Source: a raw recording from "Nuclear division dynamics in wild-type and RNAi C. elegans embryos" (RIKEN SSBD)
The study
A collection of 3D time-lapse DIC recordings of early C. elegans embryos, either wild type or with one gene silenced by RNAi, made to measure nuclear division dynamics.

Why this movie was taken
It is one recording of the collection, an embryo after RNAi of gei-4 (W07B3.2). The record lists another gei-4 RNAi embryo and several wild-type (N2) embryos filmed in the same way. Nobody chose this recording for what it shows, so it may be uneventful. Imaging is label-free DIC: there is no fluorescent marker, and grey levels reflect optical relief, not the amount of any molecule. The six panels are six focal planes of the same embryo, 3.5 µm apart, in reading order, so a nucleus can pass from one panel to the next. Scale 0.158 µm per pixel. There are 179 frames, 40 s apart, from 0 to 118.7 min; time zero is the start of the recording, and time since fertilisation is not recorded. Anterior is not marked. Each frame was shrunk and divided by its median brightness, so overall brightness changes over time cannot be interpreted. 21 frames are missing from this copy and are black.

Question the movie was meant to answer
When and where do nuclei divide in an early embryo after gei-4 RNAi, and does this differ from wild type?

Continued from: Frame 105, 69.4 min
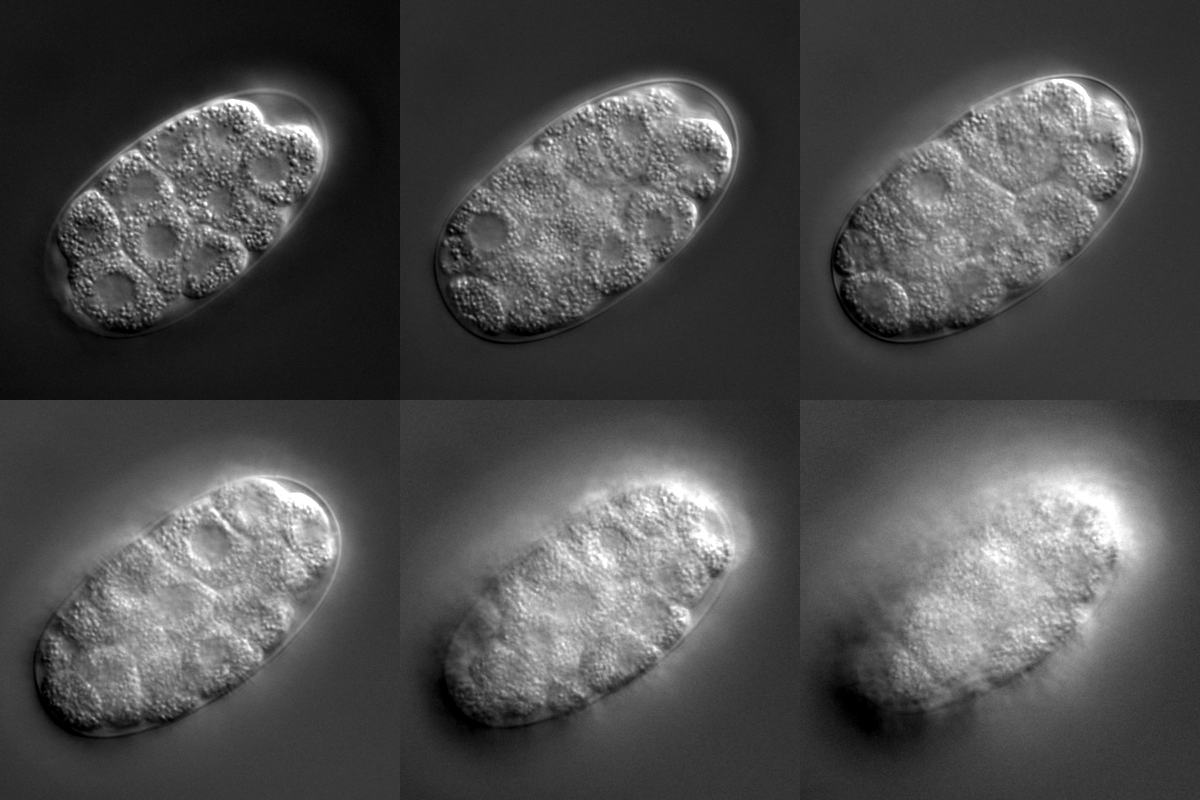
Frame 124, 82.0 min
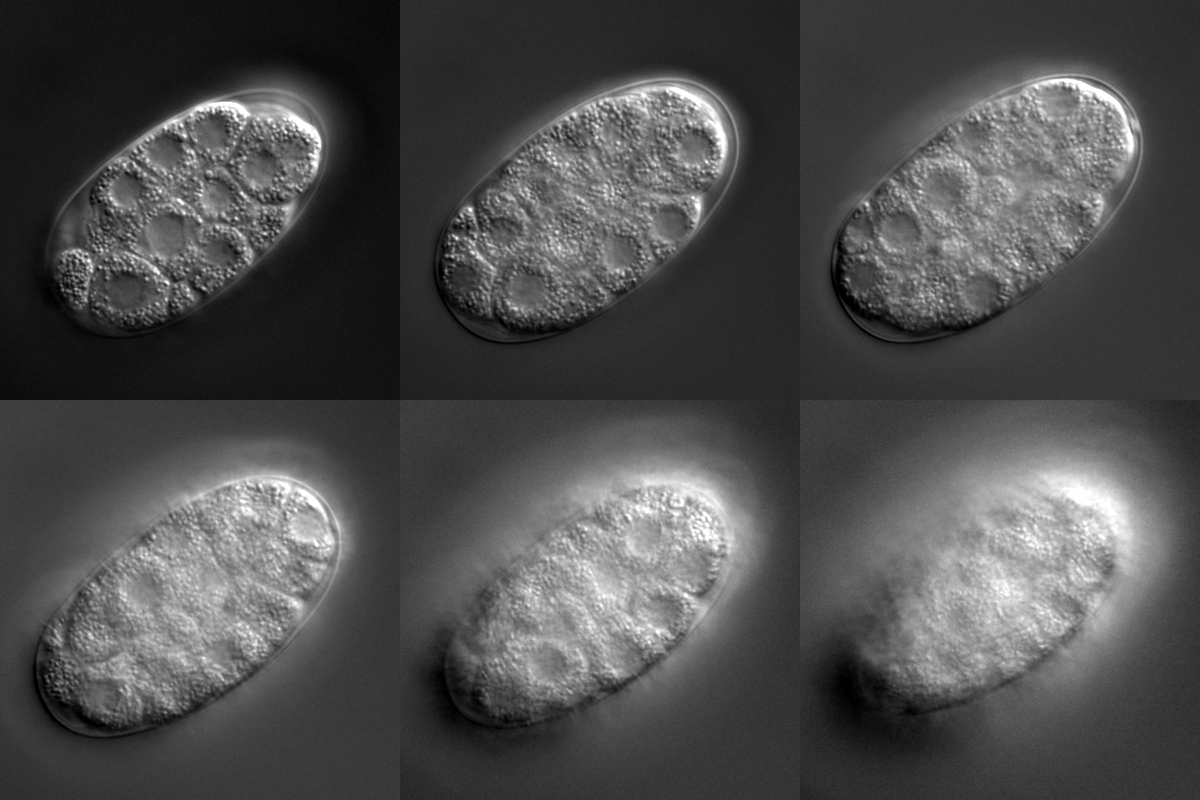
The AB descendants are in a long shared interphase while the MS daughters divide and the two E daughters begin to sink. The shallow anterior AB daughters show compact, well-bounded nuclei by 73.4–76.0 min and keep them to 82.0 min, and the anterior clefts close in most planes, consistent with cortical relaxation and adhesion after cytokinesis.

Deep in the embryo, the two large nuclei of the presumed MS daughters lose their outlines between about 75.3 and 77.4 min. They are probably dividing, about 20 min after MS did, close to the 22–24 min known in wild type (PMC4152275), though I see no clear spindle or furrow.

The Ep nucleus, in the second plane at 69 min, lies in the third from 76 min, and a cell over it withdraws from the adjacent shell. The Ea nucleus drifts from about 9 to 10.5 µm inside its flank. In wild type, Ea and Ep are the first cells to internalise, at the 26-cell stage, by myosin-driven apical constriction (PMC10081768), so this is probably the start of gastrulation; myosin is not visible here. At the posterior, a small granular cell, probably a P3 daughter, reaches the first plane by 76.0 min. The shallow C daughters keep round nuclei. No gei-4 effect is clear.

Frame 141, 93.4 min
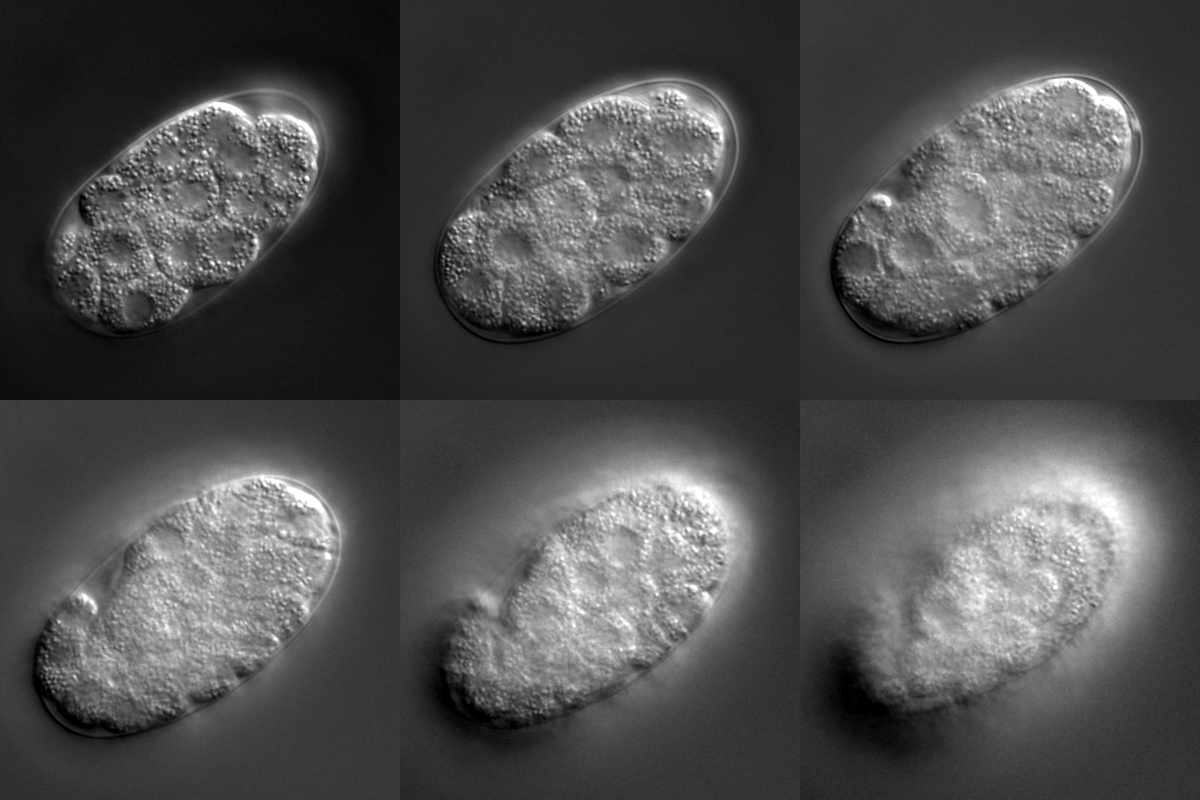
The AB descendants are entering their fifth division round while the E daughters move inward, still undivided. Anterior AB nuclei are still bounded at 89.4 min, but shallow ones fade by 91.4 min and most middle-plane ones by 93.4 min, placing envelope breakdown mainly in between. Their cells also round and separate at the surface, as expected from mitotic cortical tension; completed partitions are not clear. The interval since the last AB round is about 26 min, continuing the lengthening expected in wild type.

Both C daughters divide earlier: their nuclei disperse around 85–86 min as the cells stretch, and daughter nuclei then reappear and enlarge. That is about 25 min after C divided.

The Ea nucleus stays large and round in the third plane but moves from about 10.5 to 15 µm inside its flank, with Ep beside it. From about 86 min the flank over them indents around a small refractile body, perhaps a polar body. Cells leaving the surface would leave such a dip, so this is probably E-cell ingression, with neighbours' mitotic rounding adding to it. Its place and the E cells' delayed division match wild-type gastrulation. No clear gei-4 effect is visible.

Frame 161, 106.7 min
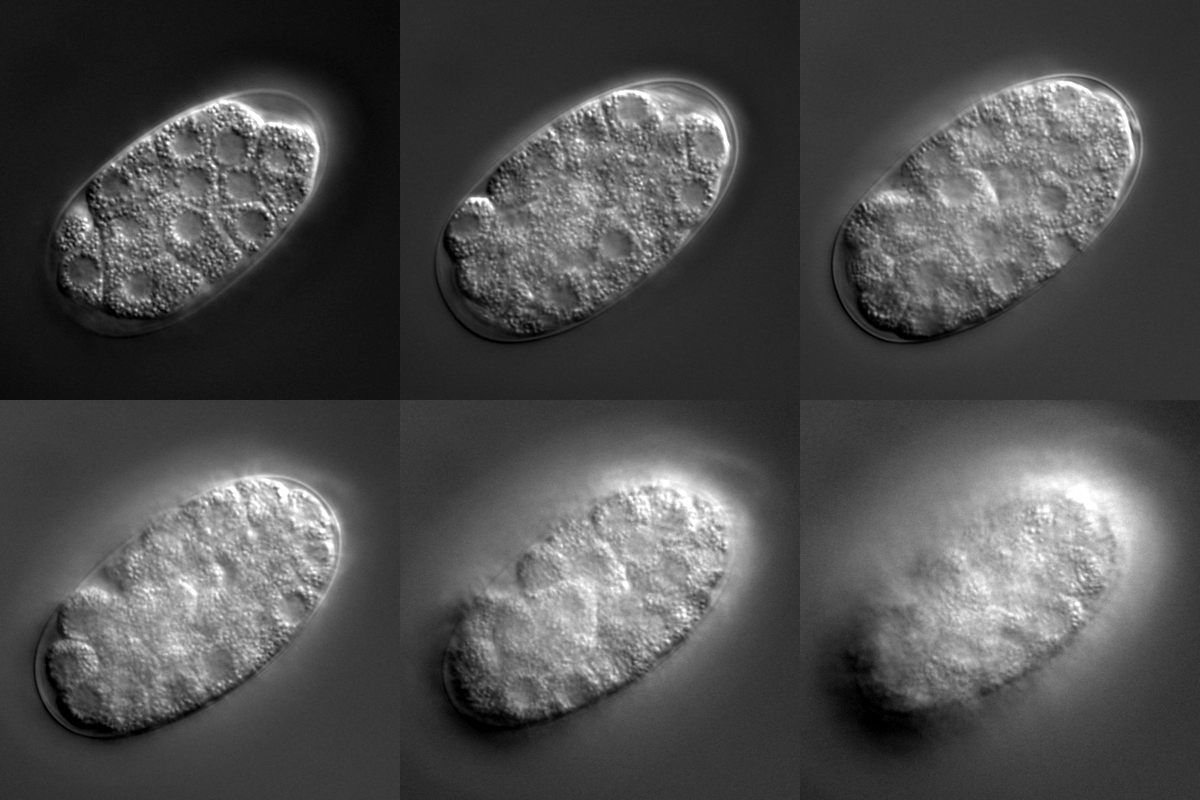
The AB lineage has finished its fifth round and returned to interphase, which would make 32 AB cells if every one divided. Partitions cut through the shallow cells by 95.4–98.0 min, and round nuclei are back in most of them by 100.0 min. These nuclei then sharpen and probably grow, until the shallowest plane holds about nine at 106.7 min. They are mostly smaller than those of the previous interphase, as expected when cells divide without net growth. I cannot trace every pair.

The Ea nucleus loses its outline around 94–96 min, well inside the embryo, so Ea is probably dividing about 38 min after its birth. Wild-type E daughters likewise take about 40–42 min, twice as long as MS daughters, and divide only after ingressing (PMC4152275); Ep's division is not resolved. Large rounded cells then fill the centre beneath the indented flank and probably include the internalised E descendants, though I cannot follow each one.

The shallow posterior cell, of the C lineage, keeps its large nucleus throughout, so the lineages remain out of step. Beside it, a cell with a clear nucleus enters the first plane from about 100.0 min, while the mass draws back from the posterior shell. No gei-4 effect is clear.

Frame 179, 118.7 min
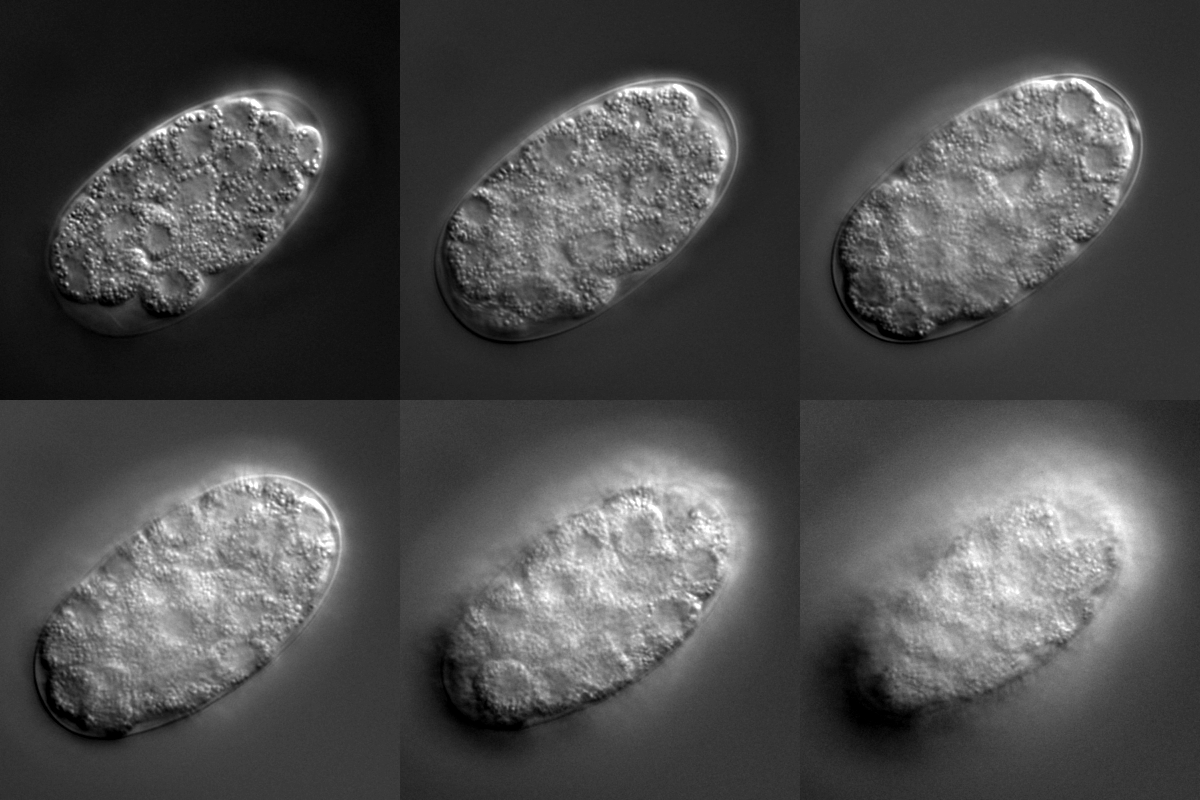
The AB lineage is entering its sixth division round, now visibly less in step, as the recording ends. Most shallow nuclei stay bounded until about 112.7 min. A central one becomes a bar by 114.7 min, and anterior ones disperse by 116.7 min, leaving broad granule-poor zones that are probably spindles. Fresh clefts and smaller round cells at 118.7 min suggest cytokinesis has begun, while nuclei in deeper anterior planes remain intact. Onset is roughly 23 min after the last round, so the cycle has not lengthened further in these cells.

The large shallow posterior cell rounds up and bulges into the shell space. By 118.7 min it is smaller and clefted from its neighbour, so it has probably divided.

Meanwhile the indented flank smooths out by about 116.7 min. Neighbours may be closing over ingressing cells, as in wild-type gastrulation, though relaxation alone could explain this.

No obvious gei-4 defect appears, but knockdown is unverified, and subtle timing differences need comparison with N2.

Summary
The early *C. elegans* embryo divides without growing, and inherited polarity gives its lineages different cycle clocks. The zygote's envelopes broke down around 2.7 min, and by 6.0 min it was cleaving unequally into AB and P1. AB began cytokinesis by 19.3 min and P1 had divided by 22.0 min, probably as a spindle confined by the eggshell skewed AB's division. The four cells then compacted by 28.7 min, presumably through adhesion and falling cortical tension. ABa and ABp divided along the depth axis around 32.7–34 min, EMS around 38–39 min and P2 by 41.3 min, giving eight cells. Further AB rounds followed near 49, 67 and 94 min, with a sixth beginning around 113–119 min. MS and E divided near 57 min, C near 61 min, P3 probably near 67 min, the MS daughters near 76–77 min and the C daughters near 86 min. The two E daughters instead stayed undivided and sank inward from about 76 to 93 min, probably gastrulating; Ea then lost its nuclear outline around 94–96 min. Nuclei repeatedly dispersed, re-formed and enlarged, becoming smaller over successive divisions. By the end, the AB cells were less in step and the flank over the E cells had smoothed.

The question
The movie answers largely. Timing and position are clear through eight cells: zygote at 2.7–6.0 min, AB at 16.0–19.3, P1 at 19.3–22.0, ABa and ABp at about 31.3–34.0, EMS at 34.7–38.7 and P2 at 38.7–41.3. Cell names follow each division directly. Unequal P0 and P1 divisions, AB before P1, the AB–EMS–P2 order, MS and E before C, and a long E-daughter cycle all match wild type as known from other work. Later AB rounds are bracketed rather than traced cell by cell. Bursts of whole-embryo movement, which here coincide with the AB rounds, come at 19.0, 32.3, 49.0, 67.0 and 93.7 min, or about 13, 17, 18 and 27 min apart. In two N2 embryos filmed the same way, the corresponding bursts are about 13–15, 15, 17–18 and at least 24 min apart, and in the other gei-4 RNAi embryo about 14, 15, 16 and 25. I therefore see no large gei-4 effect on division timing. Knockdown is unverified, temperature is not recorded, and with so few embryos differences of 1–3 min cannot be judged.

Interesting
1. AB rounds lengthened from about 13 to 27 min, and the sixth began only about 22 min after the fifth in the first cells to enter it. The lengthening is clear and shared with N2. The apparent shortening probably reflects the recording ending when only the fastest AB cells had divided; my confidence in a real change is low. Tracing histone-labelled nuclei for longer in several gei-4 RNAi and N2 embryos would test it.

2. Ea's nucleus moved from about 9 to 15 µm inside its flank before losing its outline roughly 38 min after birth, while MS daughters took about 20 min. In wild type the E cycle is stretched to 40–42 min by P2-induced WEE-1.1 (PMC4152275), which lets E cells ingress before dividing. I am fairly confident of ingression, less so of each later cell. Because GEX-3 belongs to the WAVE complex, timing ingression with membrane and myosin markers would test whether gei-4 matters for it.

3. Furrows in the zygote (6.0 min) and AB (19.3 min) closed unevenly in depth. The asymmetry is clear and known in wild type, where AB's depends on contact with P1 and coronin knockdown abolishes the zygote's while Arp2 knockdown does not (PMC10709429), so it need not involve gei-4. If gei-4 influences cortical actin through GEX-3, ring closure might change subtly; this is speculative. Labelled myosin in rapid 3D imaging, with knockdown measured and N2 controls, would test it.

